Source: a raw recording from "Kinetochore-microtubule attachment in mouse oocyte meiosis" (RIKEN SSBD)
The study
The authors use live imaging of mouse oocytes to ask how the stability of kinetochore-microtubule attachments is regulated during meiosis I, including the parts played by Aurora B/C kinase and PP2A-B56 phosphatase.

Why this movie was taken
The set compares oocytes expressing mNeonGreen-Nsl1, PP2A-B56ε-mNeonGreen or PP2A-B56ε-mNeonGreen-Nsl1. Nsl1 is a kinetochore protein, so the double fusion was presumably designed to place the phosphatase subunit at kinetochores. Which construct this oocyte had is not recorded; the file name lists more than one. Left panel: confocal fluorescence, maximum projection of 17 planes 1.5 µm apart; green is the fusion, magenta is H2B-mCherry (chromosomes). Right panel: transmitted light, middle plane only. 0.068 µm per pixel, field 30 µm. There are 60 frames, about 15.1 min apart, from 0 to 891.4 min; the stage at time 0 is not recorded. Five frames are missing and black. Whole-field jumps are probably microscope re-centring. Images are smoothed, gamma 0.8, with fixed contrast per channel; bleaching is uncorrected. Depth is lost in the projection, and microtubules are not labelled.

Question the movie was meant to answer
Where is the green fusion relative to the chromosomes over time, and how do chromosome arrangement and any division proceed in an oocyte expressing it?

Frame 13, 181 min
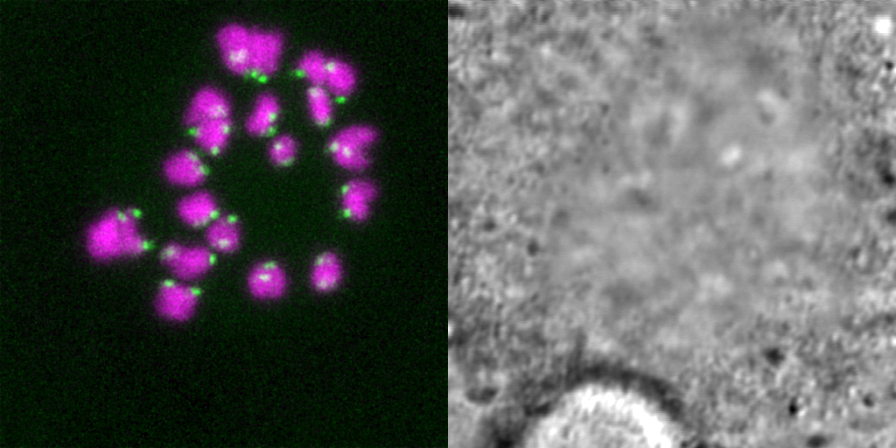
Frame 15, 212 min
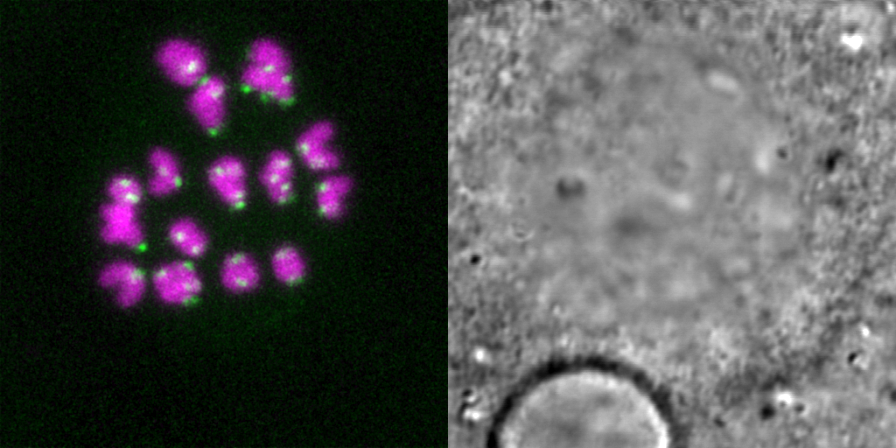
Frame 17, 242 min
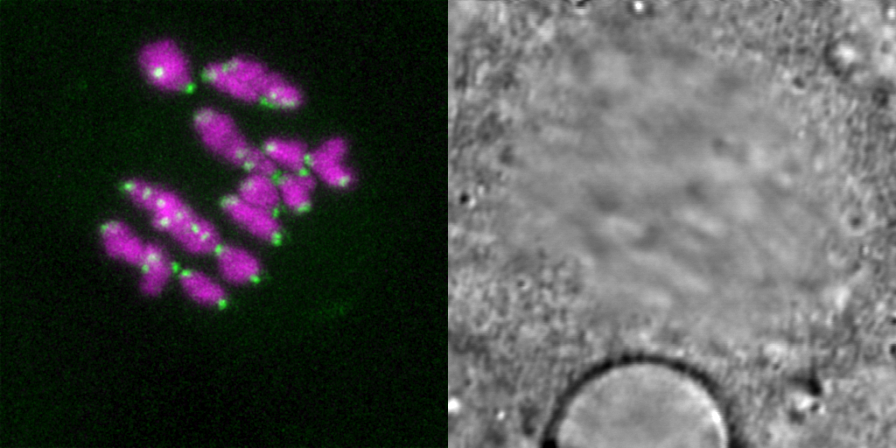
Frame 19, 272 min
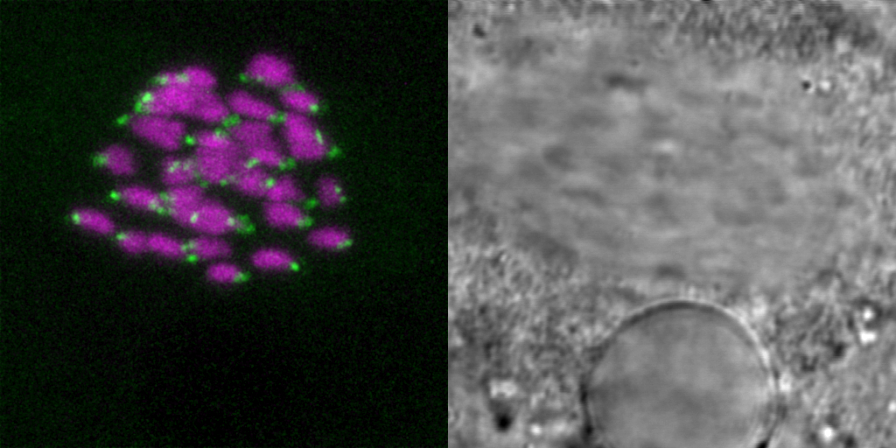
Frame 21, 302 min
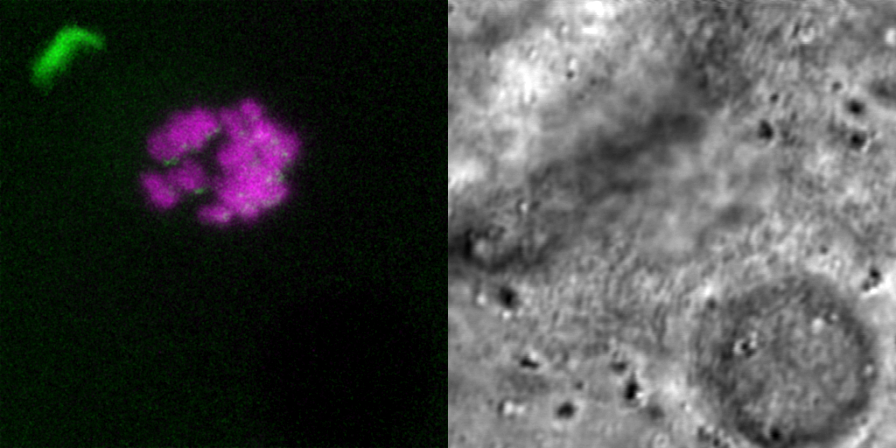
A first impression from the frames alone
Homologues separate from staggered, highly stretched bivalents with no metaphase I plate. Seen: homologous kinetochore dots go from about 1.5-2.3 µm apart (212 min) to 3-4.5 µm (242 min) and up to about 5.5 µm (257 min) while bivalents stay spread along the axis. By 272 min there are more bodies than 20 bivalents allow, many with dots at one end, and by 287 min one set has left. Known: mouse oocytes normally align for hours before anaphase I. Inference: strong attachment or tension without congression may have satisfied the checkpoint about 4-4.5 h after envelope breakdown, which would uncouple biorientation from alignment. Premature loss of arm cohesion is an alternative.

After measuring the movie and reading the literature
Two eggs divided soon after chromosome pairs stretched
In two of four mouse eggs, the chromosome pairs separated within an hour of looking stretched along one direction, against roughly two to three hours in the other two, but flat images cannot say how much of this is viewing angle, and only one of the two was clearly less lined up than the eggs that waited.

The tests that would decide this, 3D kinetochore tracking, checkpoint or APC/C reporters and known constructs, cannot be run on these files. What follows is a projected, four-oocyte comparison.

In the main oocyte the first reader's distances hold. Paired kinetochores lie 1.4-2.6 µm apart at 212 min and 3.7-5.6 at 257 (few hand-chosen pairs). Body counts go from 16-19 to 24 at 272 min, many bodies carry dots at one end, and by 287 min one set remains beside a green midzone. No frame in this window is missing. Homologues separated between 257 and 272 min.

"No metaphase plate" is too strong for this oocyte. The chromosomes were closing up, from 4.8 to 3.3 µm SD along the axis in 45 min. The last value equals the loosest late frame of L13 (3.29), and the scatter of local band position, 1.3 µm, is no greater than in L13 or L6 just before anaphase. L25 is clearly looser (4.1 µm) and separates with trailing bodies. A plate tilted by 21-38 degrees would also give the L27 spread.

The better-supported difference is duration. Across four analysis settings, at thresholds 0.20-0.25, separation follows aligned stretching by 15-60 min in L27 and 0-30 in L25, against 151-197 in L13 and 115-125 in L6. At thresholds of 0.30 and above this is not robust: one setting gives 31-61 min for L13, and some movies never cross. The measure was devised after looking. Projection could also make it: a spindle seen end-on that later turns would appear to stretch late. Time from envelope breakdown to anaphase is free of that problem and points the same way, 4.0-4.8 h in L27 and L25 against 4.9-6.0 h in the others, but the gap to L6 is small.

My reading, at about 0.55, is that 2 of 4 oocytes had a truly short metaphase, with anaphase not waiting for alignment. In principle this is known: rare misaligned bivalents are tolerated (PMC3898714), the relevant clocks are described as independent (PMC7072534), and MPS1 inhibition or MAD2 removal advances anaphase (PMC12214816). The last is the nearest paper opened. Sgol2 or Kif11 loss instead delays the transition.

The cause is unseen. A kinetochore-tethered phosphatase is one candidate, since L13 has faint, rising dots unlike L27 and L25, but L6 has bright early dots and forms a plate. That tension satisfied the checkpoint is untested; the stretch may be the start of anaphase pulling. Cohesion loss alone is unlikely given the midzone and departing set. The source figure could not be opened. Unblinding the four files and measuring the z-stacks would settle most of this.

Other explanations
1. Viewing angle: a spindle seen pole-on that turns into the image plane, making stretching look late and a plate look staggered (about 0.25 as the main account). For: rings to about 212-242 min; the image axis turns during frames 15-19 in L27; 21-38 degrees of tilt suffices for the spread. Against: dot counts do not drop at the ring stage (42-51, against 49-54 in frames 17-18; weak); anaphase is also earlier on the clock.
2. Ordinary variation between oocytes (about 0.2). n=4, 15.1 min sampling in three; breakdown-to-anaphase runs 4.0-6.0 h with L25 and L6 almost touching.
The next two are possible causes if the short interval is real, given as shares of that case:
3. PP2A-B56ε-Nsl1 fusion acting on attachment or checkpoint (about 0.35). For: L27 and L25 share a date and have bright dots early; L13 has faint dots that rise to a plateau near 290 min, as progressive B56 recruitment could give. Against: L6 also has bright early dots and a plate; contrast is per movie; all four show green at the midzone; no construct labels.
4. Any overexpressed kinetochore fusion weakening the checkpoint (about 0.25). Not separable from 3.
5. Loss of arm cohesion without APC/C activation (about 0.05 overall). Against: most bodies separate within one or two frames, a midzone forms, one set departs, and a dispersed metaphase II-like array follows.
6. Plate lasting under 15 min between frames: possible; would not remove the short interval.

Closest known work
Nearest opened: PMC12214816 (passages; same laboratory). MPS1 inhibition or MAD2 removal accelerates anaphase; with proTAME, MPS1 inhibition delays bipolarisation and increases misaligned chromosomes. Same: early anaphase and poor alignment from kinetochore regulation. Differs: cause, and without proTAME bipolarisation was not delayed. Left as new: only a possible instance in oocytes of this fusion set, construct unknown.
PMC7072534 (opened; review): Yoshida 2015 and Lane 2012 described as proposing separate timing of stabilisation, biorientation and APC/C activation. Same principle; no such movie.
PMC3898714 (opened): division tolerates rare misaligned bivalents; cites Lane 2012 and Gui and Homer 2012 (titles only seen), that checkpoint signalling is uncoupled from alignment or position.
PMC3816256 (opened): Sgol2 loss gives hyperstretched bivalents and poor congression but delays APC/C activation, the opposite timing.
PMC12457643 (passages): Kif11 dose loss gives partial bipolarisation and uneven stretching but delays or blocks anaphase.
PMC7363986 (passages): vitrified oocytes with attachment errors and no delay of polar body extrusion.
PMC9747930 (abstract only): DRP1 loss gives premature cohesin degradation and segregation.
PMC6416240 (abstract only): cyclin B1 destruction begins before alignment is complete.
PMC10155811 (abstract only): human Bub1 joined to PP2A-B56 supports alignment but impairs the checkpoint.

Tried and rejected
The first axis calculation used a wrong coordinate order and was discarded (its body and dot counts do not depend on the axis), then repeated. Three hand-chosen pairs were dropped: 8.4 and 8.0 µm, spanning two bivalents or missing a dot, and 2.46 µm at 257 min, with refined intensities near background. The single-threshold interval of my first draft (15-30 min for L27) was too narrow: L27 is 15-45 min at that setting, and the threshold sweep replaced it. My earlier "fivefold with no overlap" is withdrawn, because at threshold 0.30 one setting gives L13 31-61 min. Late L6 coherence falls as packed bodies merge. Dot brightness cannot assign constructs. Exact chromosome counts after division were not attempted.

